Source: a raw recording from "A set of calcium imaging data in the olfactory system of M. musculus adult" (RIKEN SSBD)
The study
In vivo two-photon GCaMP imaging of the adult mouse olfactory system (sensory neuron cell bodies, their axon terminals in glomeruli, and mitral/tufted cells), comparing activity during nasal airflow and during odors at several dilutions.

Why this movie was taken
It is one trial of many; this one is labelled benzaldehyde 1:2000 (odor and dilution inferred from the file label 'bz2000'), and another in the series is an increase in airflow. It shows olfactory bulb glomeruli, with signal inferred to come from mitral/tufted cell dendrites; GCaMP variant not recorded. Artificial sniffing, one cycle per 0.6 s (inferred). Both panels show the same 473 x 24 µm strip. Top: gray fluorescence, lightly smoothed. Bottom: dF/F against the mean of 36-41 s, with 4 µm blur and detector offset not subtracted: black no change, red +30%, yellow +80%, white +150% or more, blue -25%, cyan -50%. Frames are 0.109 s apart, each the mean of 3 scans, covering 36.0-63.8 s of a 70 s recording. Stimulus times are not recorded; onset near 43 s is inferred from sampled trials of the series, and the end is unknown. No motion or bleaching correction, so movement can mimic signal change. The trial was not chosen for its content and may be uneventful.

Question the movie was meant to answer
Does fluorescence along the strip change around the inferred odor time, and if so where, in which direction and with what time course?

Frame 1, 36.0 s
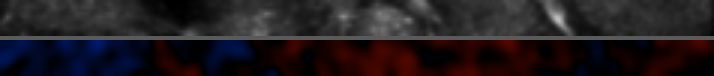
Mitral and tufted cells, the bulb's output neurons, are idling here with weak, uneven calcium before the inferred odor onset. Each normally sends an apical dendritic tuft into a single glomerulus, where axons of sensory neurons sharing one odorant receptor release glutamate onto it. The resulting depolarization admits calcium and GCaMP brightens, while periglomerular and other local interneurons inhibit the tufts and can push calcium below rest. Many sensory neurons also respond to airflow itself, so artificial sniffing every 0.6 s probably keeps this network partly active without odor. Benzaldehyde should add receptor-specific drive, so neighbouring glomeruli could be excited, suppressed or unaffected.

The strip cuts through granular patches of neuropil, probably dendritic tufts, brightest near its middle, and one brighter oblique process that may be a dendrite. A dark gap could be a blood vessel or unlabelled tissue; glomerular borders cannot be assigned with confidence. Against the 36-41 s mean, the central tufts sit slightly high, while the dim neuropil beyond the dark gap sits slightly low. These modest deviations fit sniff-linked or spontaneous fluctuation, but noise or small tissue movement would look similar, and one frame cannot separate them. No strong activation is present.

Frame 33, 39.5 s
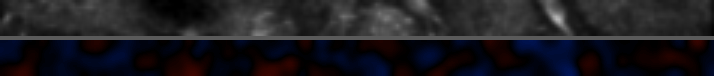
The mitral and tufted dendrites rest on a sniff rhythm rather than at a constant calcium level. The central tuft's calcium rises and falls about once every 0.6 s, by roughly 10% either side of its mean, through all six cycles from 36.0 s. It matches the artificial sniff and needs no odor, so airflow through the nose is probably driving this tuft's sensory axons; airflow-evoked input reaches about half of all glomeruli in earlier studies [PMC13116878].

The glomerular territories share this drive unequally. Neuropil between the dark gap and the tuft swings by only 3-4%, about 0.1 s later, neuropil across the gap by 1-2%, and the block beside the bright oblique process shows no clear pulse. Such differences suit receptor-specific sensitivity to airflow. The tissue shows no sideways movement at this rhythm, though axial movement is not excluded.

No patch rises or falls lastingly. The oblique process sits about 5-7% low near 38.7-39.0 s and then recovers.

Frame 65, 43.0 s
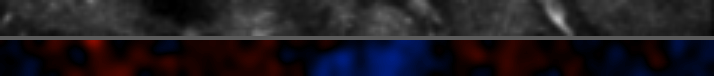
The central tuft keeps following the sniff cycle, with no sustained loss of calcium before the inferred odor onset. It peaks near +10% at 41.4, 42.1 and 42.6 s and falls to about -10% at 41.2, 41.8, 42.4 and 43.0 s, so its average over each sniff stays within about 2% of reference. Its sensory input and local inhibition are therefore probably unchanged, and each low moment is simply the trough between airflow-driven volleys.

The rest of the strip beats weakly in step: the slight dimming across much of it at 40.0 and 40.6 s falls at the tuft's troughs, as expected if one nasal rhythm reaches many glomeruli. Neuropil between the dark gap and the tuft peaks at about 7-8% at 42.2 and 42.7 s, the upper end of its resting pulses.

This is the baseline an odor response must change, either by lifting a territory above its pulse or by weakening the pulse itself. Neither has happened by 43.0 s.

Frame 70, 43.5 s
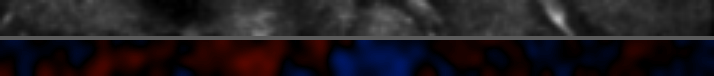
The central tuft completes another sniff cycle: its calcium rises from about -10% at 43.0 s to +8% at 43.2-43.3 s and returns to -7% by 43.5 s. The size and timing match its resting pulses since 36 s, so this is airflow-driven input followed by decay, not an odor response.

The granular neuropil between the dark gap and this tuft brightens in the same sniff, reaching about 12% at 43.3-43.4 s near the gap and falling back to about 6% at 43.5 s. That is only slightly larger than its earlier pulses of 7-10%, and it peaks about 0.1 s after the tuft, as before. A first trace of odor could be adding to it, but an ordinary sniff is enough to explain it.

The block beside the bright oblique process remains within a few percent of reference. The mitral and tufted dendrites have therefore not clearly responded to odor by 43.5 s.

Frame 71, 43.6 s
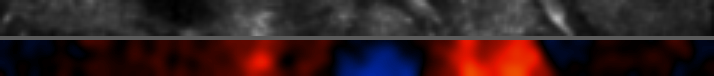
A block of neuropil between the central tuft and the bright oblique process is abruptly excited: near its reference level at 43.5 s, its calcium is roughly 30-40% above it one frame later, far beyond anything it did at rest. The patch brightens across its width and stops sharply beside the bright process, which stays in place, so movement is an unlikely cause. This looks like the tufts of one glomerulus depolarizing together, probably as sensory axons sharing a receptor release glutamate in a synchronized sniff volley. The timing fits the inferred benzaldehyde onset. In the increased-airflow trial of this strip the same block stays within several percent of reference, so airflow alone is an unlikely cause.

The neuropil between the dark gap and the central tuft is raised by about 15% near the gap, reaching about 30% at one small spot, now above its resting pulses. The central tuft, at about -12%, is at its usual sniff trough, so its low level is not yet evidence of inhibition.

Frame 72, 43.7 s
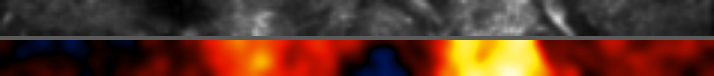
Excitation of the mitral and tufted dendrites is surging. In the block beside the bright oblique process, calcium signal climbs from roughly 30-40% to about 80-130% above reference in one 0.1 s frame. The granular neuropil itself brightens while the process stays in place, so movement cannot readily explain it. Such a steep, patch-wide rise fits many tufts sharing strong glutamate input, probably amplified by dendritic spiking and local excitation within the glomerulus.

The neuropil between the dark gap and the central tuft joins in more weakly, at about 30-60%, and now includes the part nearest that tuft. Tissue beyond the oblique process rises by about 15%, and the process itself similarly, while neuropil across the dark gap stays near rest. Such graded recruitment suits receptor-specific benzaldehyde drive. However, in this strip's increased-airflow trial every one of these weaker sites also rose, so a change in airflow at odor delivery could contribute to them, though not readily to the block.

The central tuft's low area shrinks, as it normally would on leaving its sniff trough, so this says nothing yet about inhibition.

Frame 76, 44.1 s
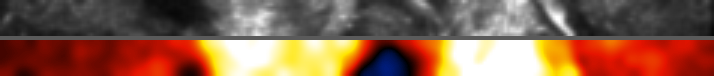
The mitral and tufted dendrites are now strongly excited in two separate territories, one slightly lagging the other. The block beside the bright oblique process reaches the top of the scale (150% or more) by 43.8-43.9 s, so its true peak is hidden. The neuropil between the dark gap and the central tuft passes about 80% at 43.8-43.9 s and reaches 150% in its part nearer the gap by 44.0 s, then slows. The lag probably reflects weaker or later receptor input to that territory, although slow GCaMP kinetics also shape the rise. Neither territory has visibly decayed, but excitation has not yet outlasted one sniff.

The central tuft misses its sniff peak: due near 43.9 s at about +10%, it reaches only -1% and falls to about -6% by 44.1 s, just as the neighbours surge. Lateral inhibition could cause this, but so could loss of its airflow-driven sensory input.

The bright oblique process climbs to about 70%. Tissue across the gap and beyond the process rises diffusely, to about 15-30%, which could be weak excitation or out-of-focus light.

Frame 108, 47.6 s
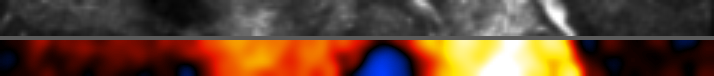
The mitral and tufted dendrites now separate into sustained, adapting and suppressed responses, all paced by the sniff. The block beside the bright oblique process stays strong across about six sniffs, which favours odor drive over a single airflow burst. Its top, hidden by the scale, reaches an estimated 215% averaged over a sniff near 44.6 s and adapts to about 140% by 47.6 s, with each sniff swinging it by some 20 points either way. The territory near the dark gap peaks around 44.6 s, then falls to about 40-50%, probably through receptor adaptation or presynaptic inhibition.

The oblique process holds near 90-100%. It also brightens strongly in this strip's increased-airflow trial while the block stays silent, so it probably belongs to another glomerulus.

The central tuft sinks to 15-25% below reference and its sniff pulse shrinks from about 10% to 2%. Losing level and rhythm together suggests weaker sensory drive; elsewhere, suppressed mitral and tufted calcium nearly always accompanies reduced glutamate [PMC8059884]. Local inhibition remains possible.

Tissue beyond the process falls back by 45.3 s, a brief, weak excitation.

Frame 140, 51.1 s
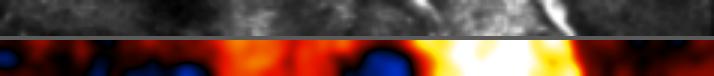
The mitral and tufted dendrites hold a steady, territory-specific odor response for another six sniffs or so. In the block beside the bright oblique process, calcium rises and falls with every sniff by roughly 20 points either side of a level near 130-145%, easing slightly around 48.8 s and regaining strength by 51.1 s. Further adaptation has stopped. Continuing receptor input, probably with recurrent glutamate excitation within the glomerulus, could maintain this.

The territory near the dark gap slows its decline, settling at roughly 35-40% near the gap and 25% near the central tuft, with a sniff pulse of 6-8% that peaks about 0.1 s after the block's. Partial adaptation to a lower plateau would produce this.

The central tuft averages lowest, about 18% below reference, between 48.5 and 50 s, then recovers to about -14% with its pulse still nearly absent. Its suppression eases while the block strengthens slightly, so it does not simply track that block's activity; reduced sensory drive or other glomeruli may contribute.

Neuropil across the gap falls to only a few percent above reference.

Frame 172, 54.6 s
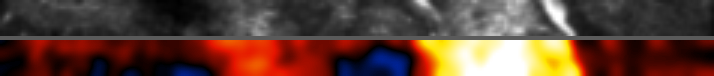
The mitral and tufted dendrites are losing some of their weaker excitation while the strong response holds. In the territory between the dark gap and the central tuft, the part nearest that tuft averages about 28% over a sniff at 52.3 s and 17% by 54.6 s. The part nearer the gap falls less, from about 42% to 34%, apart from one small spot that flares to nearly 70% around 53.4 s. The unequal decline hints at two glomeruli, or two dendrite groups, with different inputs.

The block beside the oblique process keeps pulsing with each sniff, its average easing from an estimated 155% near 52 s to 130% at 54.6 s, so a general loss of odor drive or bleaching is unlikely. Receptor adaptation or presynaptic inhibition of weakly driven axons probably contributes.

The central tuft stays 10-13% below reference with little sniff pulse. The narrow low zone between it and the fading territory comes and goes with the sniff, so no spread of inhibition is shown.

Neuropil across the gap begins to creep up, from about 3% to 11%.

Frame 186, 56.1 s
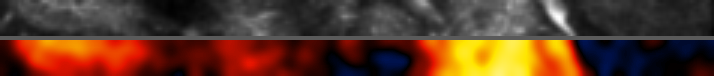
The mitral and tufted dendrites switch response state together within about half a second, as they might if benzaldehyde had just been withdrawn. The central tuft jumps from about -13% at 55.55 s to +8% by 55.8 s, and its sniff pulse returns at once; the dip at 56.1 s is its ordinary trough. Inhibition or interference with its airflow input has probably ended.

The block beside the bright oblique process weakens from its 55.5 s trough onward, losing roughly a third of its sniff average and skipping its peak due near 55.8 s until 56.1 s. Weaker odor drive could both shrink and delay each volley. The oblique process falls to about 60%, tissue beyond dips to reference or just below, and the territory near the gap declines gradually.

Neuropil across the gap, creeping up since about 54 s, surges to an average near 40% at 56.0 s. This is probably an off response; some mitral and tufted cells respond to falling odor concentration [PMC6397952]. When the response in this strip's airflow trial ends, the same neuropil falls instead, so an airflow change alone is an unlikely cause.

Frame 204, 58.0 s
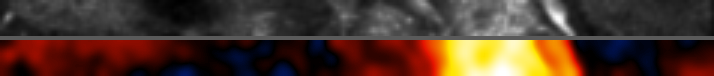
The mitral and tufted dendrites no longer act together: the weaker responses are ending while the strong block is re-excited. The block beside the bright oblique process reaches its lowest sniff average, an estimated 75-80%, near 56.3 s and climbs to about 110% by 58.0 s, so the fall at 56 s was a trough rather than a lasting decay. Its pulse now comes about 0.4 s after the central tuft's, although the two were nearly in step during the odor response; a longer response latency under weaker drive is a possible reason.

The territory near the gap pulses briefly to 25% at 56.4 s, then falls to reference or slightly below by 57.7 s. The central tuft again swings with every sniff, between about -3% and +16%, averaging 7% above reference, so its suppression has fully lifted. Neuropil across the gap pulses through four sniffs, at 56.0, 56.5, 57.2 and 57.7 s, before fading to about 12%, more like a transient off response than noise.

Residual odor may still drive the most sensitive glomerulus; recurrent excitation could also sustain it.

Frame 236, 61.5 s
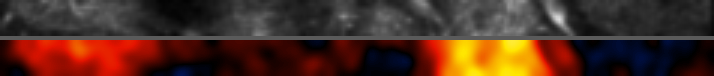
The mitral and tufted dendrites of the strongest glomerular territory are finally losing their excitation, while neuropil across the dark gap becomes active again. The block beside the bright oblique process averages highest, about 120%, at 59.0-59.7 s, then loses height with each sniff from 59.8 s, down to peaks of about 70% and troughs of about 50% by 61.5 s. Decay over about 2 s, too slow for GCaMP kinetics alone, suggests drive fading as odor clears or receptors adapt. The oblique process rises and falls alongside the block, reaching about 17%; they may share some late drive, but light from the block could add to this.

Across the gap, calcium returns nearly to reference at 58.6 s, rebounds to about 35% at 59.5 s, sags to 10% near 60.5 s, then reaches 25-30% by 61.4 s. These recurring bursts last longer than a sniff and could be spontaneous drive or continuing release from inhibition.

The central tuft keeps its regular sniff pulse of about 6% either way, while its average slips from about 6% above reference to near it.

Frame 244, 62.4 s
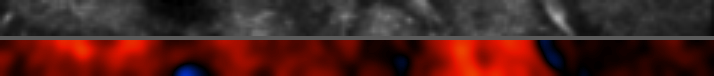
The mitral and tufted dendrites of the strongest territory keep losing excitation, in steps rather than smoothly. Calcium in the block beside the bright oblique process drops from about 70% to 40% between 61.6 and 61.85 s, rebounds to about 50% near 62.1 s, then falls to roughly 30%, its lowest since the response began. Each step is one sniff, so weakening sensory volleys probably produce them; odor clearance is now likelier.

The oblique process reaches reference by 61.9 s while the block stays raised, which weakens the case for a shared glomerulus; it then dips slightly, possibly a small shift.

Neuropil across the dark gap sags at 61.6 s, peaks near 62.0 s at about 35% on average, and sags again at 62.3 s, while the central tuft, still on its regular sniff rhythm, is low when it is high. The slow bursts therefore carry sniff modulation with roughly opposing phase. Different input latencies or local inhibition could set this opposition, though axial movement linked to airflow is not excluded.

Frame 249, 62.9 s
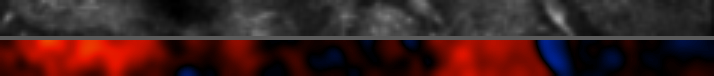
The neuropil across the dark gap keeps pulsing, consistent with mitral and tufted dendrites following the sniff cycle. Its calcium averages 20-25% at 62.5-62.6 s, sags to about 13% at 62.8 s and rises again to about 23% by 62.9 s. With the 62.0 s peak, this adds a further cycle at roughly 0.6 s spacing, strengthening the airflow-driven explanation. The central tuft again dips when this neuropil peaks, then returns to reference by 62.8-62.9 s. Different sniff phases or local inhibition could produce that opposition, but axial tissue movement remains possible.

The block beside the bright oblique process slows its decline and pulses between about 20% and 30%, peaking at 62.7 s, between the peaks of the other two. Some drive probably persists and full recovery is not established. The territory between the gap and the central tuft slips toward reference in most parts. The oblique process stays about 10% below reference while this block is raised, further weakening a shared glomerulus. It also sank below reference after this strip's airflow trial, so a real undershoot is plausible, though a small focal shift could look the same.

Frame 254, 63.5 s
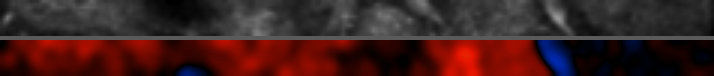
The mitral and tufted dendrites of different territories pulse at different phases of what is probably the sniff cycle. Neuropil across the dark gap peaks at about 25% on average (45% at its brightest) at 63.0-63.1 s, about 0.5 s after its previous peak, then falls to roughly 12% by 63.5 s. The block beside the bright oblique process is lowest then, at about 12%, and regains about 24% by 63.4 s. The central tuft dips to about -10% at 63.1-63.3 s, then returns to reference by 63.5 s, as the neuropil between it and the gap rises weakly to about 15%.

The three territories thus peak in turn within one sniff: across the gap, then the block, then the tuft. Differing receptor latencies or local inhibition could set this order. The dip along the oblique process deepens only slightly and does not follow the cycle, and no sideways movement keeps this rhythm, though axial movement is not excluded. The strong block's residual signal is not decaying steadily: sniff modulation now rides on a modest elevation, so full recovery remains unproven.

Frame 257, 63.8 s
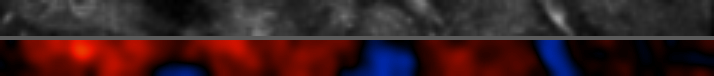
The mitral and tufted dendrites of different territories swing in opposite directions once more. Neuropil across the dark gap rises slightly from about 12% at 63.6 s to 17% by 63.8 s, with one spot just above 30%. The territory between the gap and the central tuft holds near 15%. Meanwhile the strong block falls from about 20% to 10%, its lowest since the response began, and the central tuft drops from reference to about -14%, the trough of its regular sniff pulse.

This repeats the opposition seen at 63.1 s, as differing input latency or local inhibition could produce, but the across-gap rise is still under way about 0.7 s after its last peak, so that neuropil follows the sniff more loosely than the tuft does. The oblique process stays steadily low, although axial movement remains possible.

The strong block has lost nearly all its excitation, which fits odor clearance. Because this may be a trough of its cycle, full recovery is unproven as the movie ends.

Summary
Mitral and tufted dendrites receive glutamate from sensory axons within glomeruli, while local interneurons restrain them; GCaMP brightening reports the resulting calcium. At rest the central tuft pulses with every 0.6 s sniff, by about 10% either way, and other territories do so weakly or not at all. At 43.6 s a block of neuropil beside the bright oblique process was suddenly excited, passing 150% by 43.8-43.9 s. It peaked at an estimated 215% averaged over a sniff, adapted to about 140% by 47.6 s and held there, pulsing with each sniff, until 55.5 s. The territory between the dark gap and the central tuft peaked near 44.6 s and faded unevenly to about reference by 57.7 s. The central tuft lost its pulse from about 43.9 s and sank to about 18% below reference on average, then regained both abruptly at 55.6-55.8 s. The block fell at that time, recovered to about 120% by 59 s and dropped to about 10% by 63.8 s. Neuropil across the gap, weakly active early, surged at 56.0 s and later pulsed. Receptor-specific odor drive, adaptation and changes in inhibition or sensory input probably explain these differences, but none was measured directly.

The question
Yes, fluorescence changes near the inferred onset, in both directions and by territory. The block and the territory near the gap rise from 43.6 s, the central tuft falls from about 43.9 s, and neuropil across the gap responds mainly late. No change beyond the sniff rhythm precedes onset. The increased-airflow trial of the same strip starts near 43.8 s and helps with cause: there the block stays within several percent of reference and the central tuft is raised, so the block's excitation and the tuft's suppression are probably odor effects. The territory near the gap, the oblique process and tissue beyond it rise in both trials, so airflow may contribute to them. Both trials change state between about 55.5 and 56.2 s, which suggests a stimulus lasting roughly 12 s, although its times are not recorded and one trial of each kind cannot show reliability.

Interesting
1. Suppression that erases the sniff rhythm. The central tuft loses both calcium and pulse during the odor and regains them within about 0.3 s. Elsewhere, suppressed mitral and tufted calcium nearly always accompanies reduced glutamate [PMC8059884], so benzaldehyde may be cutting this glomerulus's airflow-driven input, at its receptor or axon terminals, rather than recruiting lateral inhibition onto the dendrites. The change is clear, its cause uncertain. Imaging the sensory axon terminals, or glutamate, in this glomerulus would test it.

2. Late activity across the gap. This neuropil creeps up from about 54 s, surges at 56.0 s and stays intermittently active, whereas after the airflow trial it falls below reference. It could be an off response or release from inhibition. The rise is clear, its cause uncertain. Recorded valve times, varied odor durations and blocking GABA receptors would test this.

3. Shifting sniff phase. The block pulses nearly in step with the central tuft's rhythm during the odor, but about 0.4 s after it from 57 s, while neuropil across the gap peaks when the tuft is low. Weaker odor drive may lengthen the response latency. The block's shift is consistent over about ten sniffs; the across-gap phase is looser, and axial movement is not excluded. A dilution series with recorded sniff times, and a calcium-insensitive label as control, would test it.

